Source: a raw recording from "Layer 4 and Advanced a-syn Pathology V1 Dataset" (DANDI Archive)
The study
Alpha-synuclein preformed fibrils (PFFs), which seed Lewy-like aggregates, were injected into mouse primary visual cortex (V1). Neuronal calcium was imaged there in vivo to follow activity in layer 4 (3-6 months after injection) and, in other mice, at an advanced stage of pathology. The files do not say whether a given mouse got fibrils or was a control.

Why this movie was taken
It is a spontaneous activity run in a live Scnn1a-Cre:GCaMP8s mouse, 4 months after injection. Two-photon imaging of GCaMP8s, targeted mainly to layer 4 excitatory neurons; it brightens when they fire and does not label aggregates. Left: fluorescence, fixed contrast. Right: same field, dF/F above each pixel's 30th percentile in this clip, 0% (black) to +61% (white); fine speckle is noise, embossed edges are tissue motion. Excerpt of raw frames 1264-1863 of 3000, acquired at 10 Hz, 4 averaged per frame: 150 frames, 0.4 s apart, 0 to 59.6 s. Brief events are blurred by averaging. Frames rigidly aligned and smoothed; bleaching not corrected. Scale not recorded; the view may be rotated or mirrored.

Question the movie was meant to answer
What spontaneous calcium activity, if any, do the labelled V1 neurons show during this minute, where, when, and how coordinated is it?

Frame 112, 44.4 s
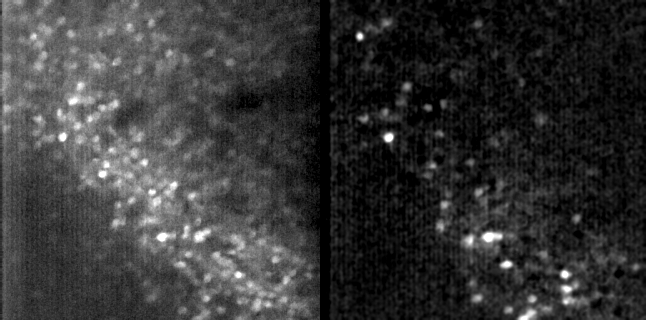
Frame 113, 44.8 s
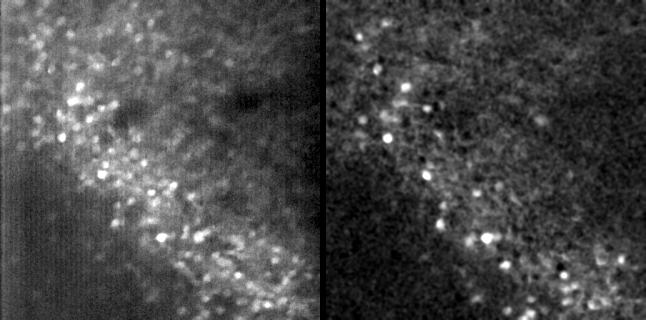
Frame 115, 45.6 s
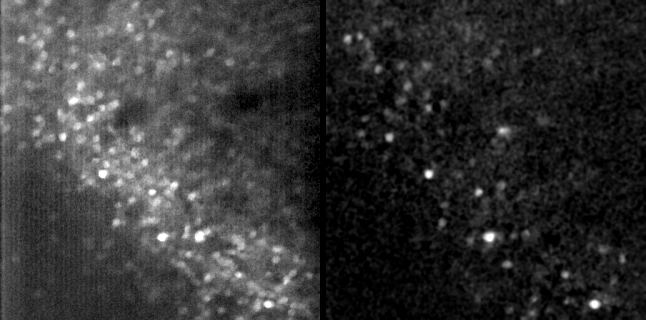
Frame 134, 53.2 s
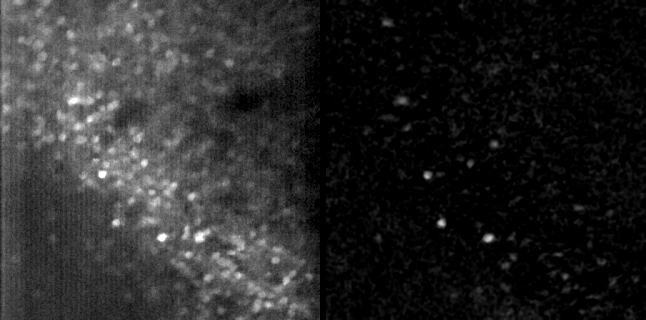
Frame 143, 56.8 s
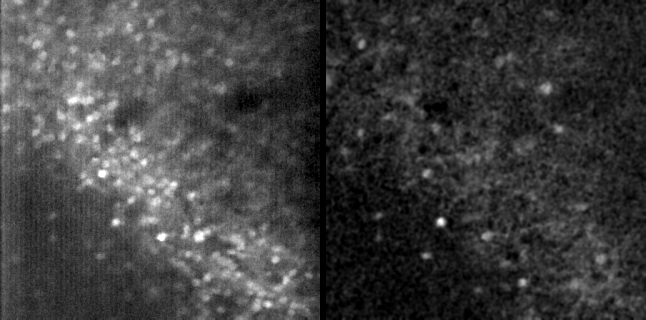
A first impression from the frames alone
The active repertoire changes around 42.4-44.4 s and the former persistent neurons do not all come back. Seen: the small neuron beyond the band, visible for roughly twelve seconds, fades by 42.4 s and is not evident in any later sheet frame; the far-end persistent neuron and one member of the touching pair also drop out. A different set then dominates: the edge, lower-band and vessel-side neurons. After this the far end often shows fine streaked texture (47.6, 49.2, 52.4, 54.4 and 56.0 s) that is mostly absent from 13.6 to 40.8 s, although some appears at 3.2 s. Inference: either a network state switch linked to arousal or movement, or the tissue settling at a slightly different position. The texture makes the second a serious alternative and affects any claim of ensemble turnover.

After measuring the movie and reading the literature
Active neurons reshuffle when the brain tissue jolts
About 42 seconds in, the tissue jolts, many neurons light up and a partly different group is active afterwards, but the image itself shifts slightly then, so a real change in firing cannot be fully separated from movement, and the share of old neurons that return is ordinary for this clip.

The first reader saw the active cells change around 42-44 s and could not tell a network state switch from tissue settling elsewhere. The change is in the pixels: comparing 12 s before and after each moment, the deepest split is at 42.4-42.8 s. The cell beyond the band, the far-end cell and the right member of the touching pair go quiet and stay quiet; edge, lower-band and vessel-side cells take over.

What cannot be settled comes first. There is no z-stack, behaviour record or raw continuation. When the main fluctuation of silent tissue is regressed out of each cell, the split weakens from -0.46 to -0.19 and stops being the deepest. This may over-correct, but it leaves firing and displacement unseparated around 42-51 s.

The event is a burst: 41-45 cells are on at 44-46 s during the clip's strongest motion. A movement or arousal bout is inferred. It does not bring in a new repertoire: 38 of its 54 cells, and 20 of the 24 active at 46.8-51.2 s, had been on before. The later set resembles those at 3.6-9 s and 20-23.6 s, but I chose those epochs after seeing the data, and the resemblance vanishes on texture regression.

Plane change is partly upheld. At 46.8-51.2 s tissue outside active cells changes its fine pattern in 4 of 4 regions, along an axis learned earlier, and sites dim below their usual floor, which an activity-only simulation scarcely produces. That simulation does, however, reproduce the link between silent structure and activity, so the link alone proves nothing.

After 52 s the silent pattern is close to that of 28-41.6 s again (0.992-0.993), yet only 7 of 20 formerly sustained cells are on. So plane change is unlikely to explain the remaining 13 absences; but earlier windows at the same lag give 12-42% return, so neither is a special switch needed.

The far-end streaks are mainly residual misalignment: registration brings them near their earlier level after 46 s. Four-frame averaging can mix positions during motion and the baseline depends on the excerpt, but many-second soma changes survive separate processing of the fluorescence panel.

Turnover correlates with motion in all five other movies, significantly in four. The record reports nothing on this and no source paper was found. Motion-linked plane artefacts in V1 are in print (Ryan et al.), as are locomotion effects on layer 4. Nothing bears on fibrils. The result is an ordinary caution for ensemble analysis.

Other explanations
1. Plane change alone (about 25%). For: structural and activity similarity between epochs go together (r = 0.81; 0.49-0.87 in 5 of 5 other movies); turnover follows motion (r = 0.57); texture regression weakens the split. Against: silent texture varies by about 2% of local brightness while cells change several-fold with differing onsets; 13 of 20 old cells stay off after structure recovers.

2. Neural state switch with a fixed plane (about 15%). For: calcium-like soma traces; set similarity without the brightest cell. Against: field-wide texture shift, minima, regression result; 20 of 24 cells of the later set had been active before, so not a new repertoire.

3. Display, averaging or registration artefact (below 4% for the cells, main cause of the streaks). The percentile baseline depends on the excerpt, and averaging 4 raw frames can mix positions during motion; but soma changes last many frames and survive left-panel registration and neuropil subtraction.

4. Bleaching or steady focus drift (below 2%). No steady brightness trend; structure returns.

5. Fibril pathology: untestable; treatment not stored, similar turnover in the other animals.

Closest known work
Nearest: PMC7318612 (opened, passages; Ryan et al. 2020). Same: axial shifts of several microns in two-photon imaging of mouse V1 during locomotion change ROI brightness and alter apparent correlation with running. Differs: synaptic boutons, vessel marker and reference volume; it says the problem is smaller for larger structures. Nothing general is left as new; what remains is this clip's case with layer 4 somata.

PMC5030095 (opened, passages; Pakan et al. 2016): locomotion effects on V1 layer 2/3 and layer 4 cells depend on context; excitatory cells largely non-responsive in darkness. Differs: running measured, GCaMP6f.

PMC8376248 (opened, passages): stable and transient ensembles in V1 over days. Differs: layer 2/3, weeks rather than seconds.

PMC8643497 (opened, passages): spontaneous and whisking-associated activity after fibril injection. Differs: somatosensory layer 2/3, nine months.

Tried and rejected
- Lateral shift as whole cause: texture axis correlates 0.06 with dy, -0.33 with dx.
- Vessel depth as plane gauge: nearly flat, uninformative.
- Structure-activity coupling as proof of plane change: an activity-only simulation gives it too.
- Skew of silent pixels: biased by the mask.
- Recurrence as evidence of neural states: significant against the lenient shuffle but lost on texture regression.
- My traces merged the touching pair; right panel used instead.
- z-stack, raw continuation, behaviour: unavailable.

